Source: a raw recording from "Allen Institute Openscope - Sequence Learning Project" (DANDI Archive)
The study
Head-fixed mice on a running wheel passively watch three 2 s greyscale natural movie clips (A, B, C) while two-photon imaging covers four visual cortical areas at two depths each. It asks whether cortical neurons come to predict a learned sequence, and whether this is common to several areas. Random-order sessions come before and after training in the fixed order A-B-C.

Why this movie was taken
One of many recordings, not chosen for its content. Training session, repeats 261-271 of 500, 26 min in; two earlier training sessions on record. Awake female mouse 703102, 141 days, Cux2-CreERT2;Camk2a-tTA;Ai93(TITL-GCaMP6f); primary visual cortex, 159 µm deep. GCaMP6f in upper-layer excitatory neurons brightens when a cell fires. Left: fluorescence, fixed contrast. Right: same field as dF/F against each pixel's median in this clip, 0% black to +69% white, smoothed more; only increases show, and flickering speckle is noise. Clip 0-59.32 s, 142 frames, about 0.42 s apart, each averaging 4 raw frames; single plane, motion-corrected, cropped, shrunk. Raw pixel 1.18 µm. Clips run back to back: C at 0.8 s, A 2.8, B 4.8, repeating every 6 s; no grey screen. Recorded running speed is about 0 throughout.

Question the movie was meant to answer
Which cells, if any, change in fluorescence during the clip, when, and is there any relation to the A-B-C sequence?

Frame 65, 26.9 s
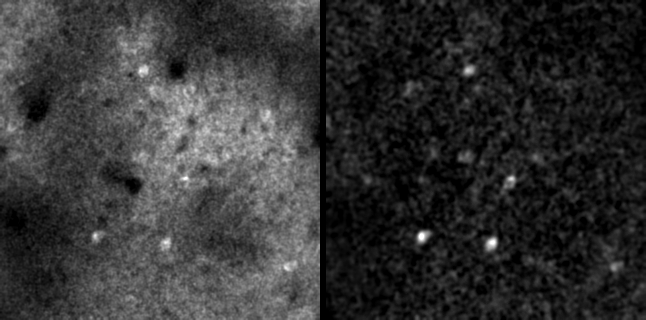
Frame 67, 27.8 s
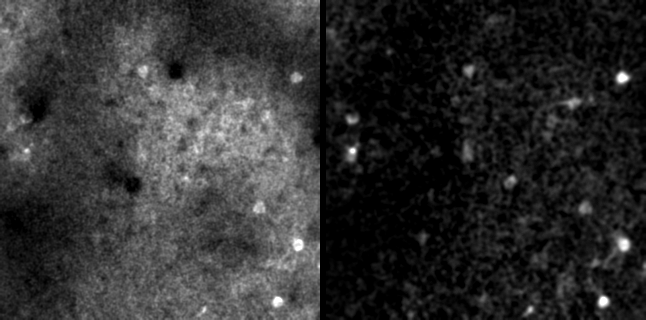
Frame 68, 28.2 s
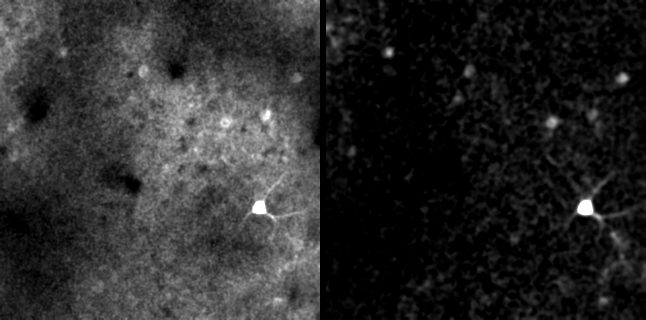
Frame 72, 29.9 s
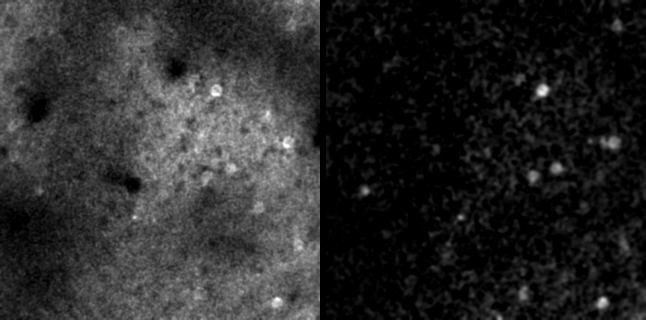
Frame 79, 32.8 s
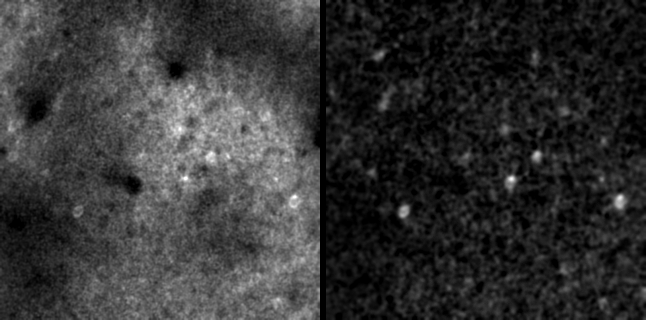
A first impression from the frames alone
After a busy episode (about 26.5-37 s), the partners marking each clip change while the anchor B and C cells stay. In early cycles B is marked by the lower-left cell plus a weak cell right of centre, which also appears at the same spot at 0.0 s (1.2 s into B). By 42.1 and 53.9 s that partner is not visible and a lower central cell, first clear at 35.8 s, fires instead. In A, the early right-of-centre pair gives way in the last four clips to a soma beside the burster and two right-hand cells. In C, a bottom-edge cell, only weak at 26.5 s, joins strongly in the last four cycles. Changes in three clip phases around one short episode suggest rapid ensemble reorganisation, or a different arousal or eye state, within a minute of a stimulus already shown over 260 times. The main rival is a small axial shift near 30 s that swapped weak cells in and out of focus. The lasting strong B and C cells argue against a large shift but not a small one.

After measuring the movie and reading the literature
Silent movie-tuned cells rejoin after a burst
After one ten-second burst of activity in the visual cortex of a mouse sitting still, 11 of 122 measured spots that had ignored a repeating film answered it on every later pass, and 7 to 8 of the 8 that could be found in earlier recordings peak at about the same film moment there, so this looks like old tuning returning, from an untested cause such as alertness or gaze.

The cause is untested: no pupil, eye or body video, z-stack or further repeats were available, and there is one episode in one mouse.

What is seen. The mouse sat almost still while clips A, B and C cycled every 6 s. For 26 s few V1 cells followed the film. From about 26.5 to 37 s active ROIs rose from 1.6 to 8.2 per frame, the wheel log left zero for the only time, and the C and B anchors each missed a pass. Afterwards the anchors resumed and 11 of 122 ROIs, silent or weak before, answered on every later pass, more than under any other grouping of the quiet cycles at five thresholds. So the gain is real. The swap is not: lost partners were mostly unreliable, one returns at 57 s, and consistent loss is no commoner than in other groupings.

What the recruited cells are. Eight of the 11 can be found in the same mouse 7 and 12 days earlier; 7 and 8 of them peak within 0.43 s of the same film moment, against about a third of other ROIs, although only 4 and 5 have clear responses there. The random-order day came before any sequence training, so no learned order is needed. With ROIs chosen from the other days, resemblance to those days rises after the episode. But without the gained cells it largely decays by the last cycles. The lasting change is therefore confined mainly to a small subset, not the whole field.

Could processing produce it? Averaging four raw frames sets timing to 0.42 s but cannot create cells on one side of the episode. The dF/F baseline is one median for the whole clip, so it treats early and late alike; the dim-pixel damping and display scaling are also constant. I used the left panel with gamma undone; clipping hides changes in the C anchor. The 59 s excerpt holds one episode, so slow fluctuation could pass for a step. Focus remains the main technical rival: static structure recovers by about 46 s while recruited cells fire on, but a 2-4% residual toward the other-day planes persists and would favour those days' cells.

Inference: existing tuning re-engaged by a change in arousal, gaze or eyelid (about 65%). State-dependent similarity of V1 movie responses is already published (PMC9481246), as are stable timing with variable gain (PMC8397750) and pupil-correlated gain (PMC8397766). What remains is one tidy within-minute example; rapid ensemble reorganisation is not supported.

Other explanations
1. Small persistent axial shift: about 15%. For: static structure changes at 26-35 s; late frames keep a residual of 2-4% of the way toward both other-day planes, several SE from zero, and the late-minus-early image has weak reliability (0.08 against 0.00 for an early-early control). That direction could itself raise resemblance to those days. Baselines at several gained cells are up 1-2%. Against: lateral shift <=0.25 px; static-pixel similarity is back to the early-early level by about 46 s (0.968-0.969), while the same measure falls to 0.956-0.961 in the episode, showing it can detect a change; gained cells still fire at 48-57 s. The depth sensitivity is uncalibrated, and weak activity is mixed into this measure.

2. Gaze or eyelid change: about 25% (counted within the best explanation). Untested. For: anchors miss passes during the episode. Against a large lasting shift: anchors and gained cells keep the phase seen on other days.

3. Plastic reorganisation within a minute: about 5%. Against: prior tuning in most matchable gained cells. The 3 unmatched, including the bottom-edge cell, which is the largest, cannot be checked.

4. Random drop-in and drop-out with slow autocorrelation: about 15%. Explains the lost partners. Against for gained cells: counts exceed all other groupings at five thresholds and 0-1 in four movies. One episode, so the link to the episode is one event.

5. Processing artefact: <1%. See full report.

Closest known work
Nearest: PMC9481246 (eLife 2022; opened, passages read). Same: similarity between V1 population responses to repeats of one movie depends on behavioural state (pupil, running), and eye position is examined. Differs: Neuropixels, two separated blocks. Left as new: one within-minute example in a still mouse, with 8 gained cells traced to earlier days.
PMC8397750 (Nat Commun 2021; opened, passages read). Same: V1 movie responses keep their timing and vary in gain. Differs: weeks.
PMC8397766 (Nat Commun 2021; opened, passages read). Same: pupil size correlates with single-trial response gain (r 0.31 for movies). Differs: arousal did not explain their across-session drift.
PMC5105162 (abstract only): rapid quiet-waking state changes track noradrenergic and cholinergic activity.
PMC11093384 (abstract only): thalamic firing is coupled to pupil over seconds to minutes.

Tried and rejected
Lateral motion (<=0.25 px). Early/late frame index of a check rejected as biased, since template frames were included; replaced by checks. Persistent focus change; small residual kept as a caveat. Lost partners: not above other groupings. Bottom-edge cell as sole driver: removing it leaves rank 2 of 35. ROI selection from this clip as the cause of the template rise: rejected, the rise remains with ROIs picked from the other day. A lasting field-wide gain rise outside the gained cells: rejected, it mostly decays. Uniform-phase binomial p values printed in a check are not used, because non-gained ROIs match in about a third of cases. Registration negative control: another mouse's field matched at 0.12 against 0.71-0.73 for the same mouse.

